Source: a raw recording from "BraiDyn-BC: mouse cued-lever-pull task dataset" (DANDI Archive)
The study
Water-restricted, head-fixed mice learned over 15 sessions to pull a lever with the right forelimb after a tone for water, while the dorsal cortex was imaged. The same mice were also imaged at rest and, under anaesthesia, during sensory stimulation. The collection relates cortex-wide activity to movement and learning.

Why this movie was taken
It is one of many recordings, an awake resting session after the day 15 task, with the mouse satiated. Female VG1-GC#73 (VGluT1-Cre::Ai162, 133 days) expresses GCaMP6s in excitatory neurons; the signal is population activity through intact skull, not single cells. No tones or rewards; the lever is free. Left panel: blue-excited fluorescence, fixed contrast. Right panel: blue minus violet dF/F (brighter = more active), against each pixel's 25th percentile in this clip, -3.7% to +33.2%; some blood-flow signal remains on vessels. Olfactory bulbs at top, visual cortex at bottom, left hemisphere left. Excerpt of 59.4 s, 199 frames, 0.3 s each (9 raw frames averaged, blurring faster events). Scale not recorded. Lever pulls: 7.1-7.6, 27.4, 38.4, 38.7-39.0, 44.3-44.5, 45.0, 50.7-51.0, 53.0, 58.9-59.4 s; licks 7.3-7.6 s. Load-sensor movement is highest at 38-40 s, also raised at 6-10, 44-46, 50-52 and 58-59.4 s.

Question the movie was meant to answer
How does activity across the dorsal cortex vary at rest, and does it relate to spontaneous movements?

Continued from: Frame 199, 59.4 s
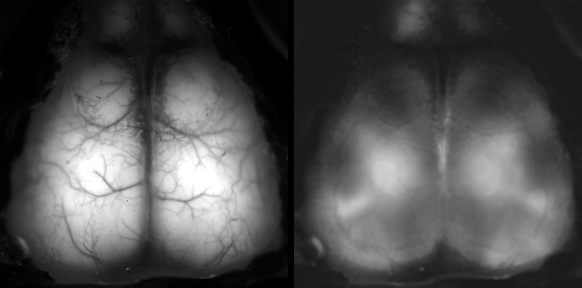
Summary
Glutamatergic neurons across the dorsal cortex fire in shifting, mostly bilateral patterns, probably coordinated by thalamic, callosal and arousal inputs. GCaMP6s reports their summed calcium with a lag. Starting from moderate frontal and lateral activity (0.0 s), the cortex produced widespread bursts at 3.0-3.3 and 17.7-18.3 s without a logged action. Nearly all of it activated at 7.5 s, during pulling, licking and movement. Between movements, frontal, visual and lateral cortex took turns (12.9-15.0, 18.6-21.9, 24.0, 29.1, 33.9, 47.7-48.6 s), separated by near-quiet periods (16.2, 33.3 s), and visual cortex was at times active on one side only (48.0, 57.6 s).

Medial somatosensory cortex, probably limb and trunk areas, and the posterolateral strips responded strongly in movement bouts (8.4-9.3, 38.4-39.9, 50.7-51.3, 59.1-59.4 s), and more weakly after the brief 27.4 s pull. Lateral somatosensory cortex led at 44.4 s, and frontal motor then anterolateral cortex around the 53.0 s pull. The responses usually collapsed within about a second, often followed by frontal suppression. The left olfactory bulb usually rose with the medial somatosensory response, about one frame later. Blood signal and slight motion may inflate diffuse changes, but the regional patterns outlast or differ from the sinus flares.

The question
The movie answers this partly. Resting activity varies widely, from near-silence to cortex-wide activation. It relates to spontaneous movement in a region-specific way: across the thirty 2 s load-sensor averages, peak medial somatosensory activity rises with movement (rank correlation 0.84 left, 0.77 right), while medial frontal activity does not (0.23 and 0.10). In the same mouse the left medial relation is similar in a task recording (0.85) and weaker in a rest recording without pulls (0.40). In other mice, running likewise activates hindpaw cortex with little net anterior lateral frontal activation, and anterior frontal fluctuations are larger at rest (PMC10592480). The pull alone predicts activity poorly: at similar low movement, the 27.4 s pull gave a left-biased medial response (about 16% against 11%) and the 53.0 s pull a frontal one. Much variation also occurs without logged actions (13.8, 18.0, 31.2, 57.6 s). Whisking, eye movements and pupil size are not available here, movement is averaged over 2 s, events are few, and blood signals remain. Cause and arousal therefore cannot be separated from feedback.

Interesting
1. Pulls accompany at least two patterns: medial somatosensory (27.9, 39.0, 51.0, 59.4 s) and frontal-lateral (44.4, 53.1 s). The amount of movement does not separate them, so different body parts, postures or ways of moving the lever may. I am confident the patterns differ, but unsure of the cause. Video tracking of limbs, face and trunk, combined with sensory maps from the same mouse, could test this.

2. Lateral frontal cortex falls below its low baseline while somatosensory foci persist or soon afterwards (40.2-40.8, 51.9-52.2 s), and also in some quiet periods (14.1, 47.1 s). This could be active motor inhibition or delayed blood absorption. The dip is clear, its origin uncertain. Electrical recordings or better haemodynamic correction, with imaging of inhibitory neurons, would separate them.

3. Visual cortex can act on one side alone: the right reached 22% at 57.6 s with 3% on the left, and the left 11% at 48.0 s with 1% on the right. In other mice visual cortex is also less symmetrical at rest than during running (PMC10592480). One-eye visual input, eye movements or local internal drive are possible. The asymmetry is clear, its cause unknown; imaging in darkness with eye tracking would test it. An apparent visual-to-frontal order seen three times is not supported, because visual activity does not predict later frontal activity better than shuffled data.

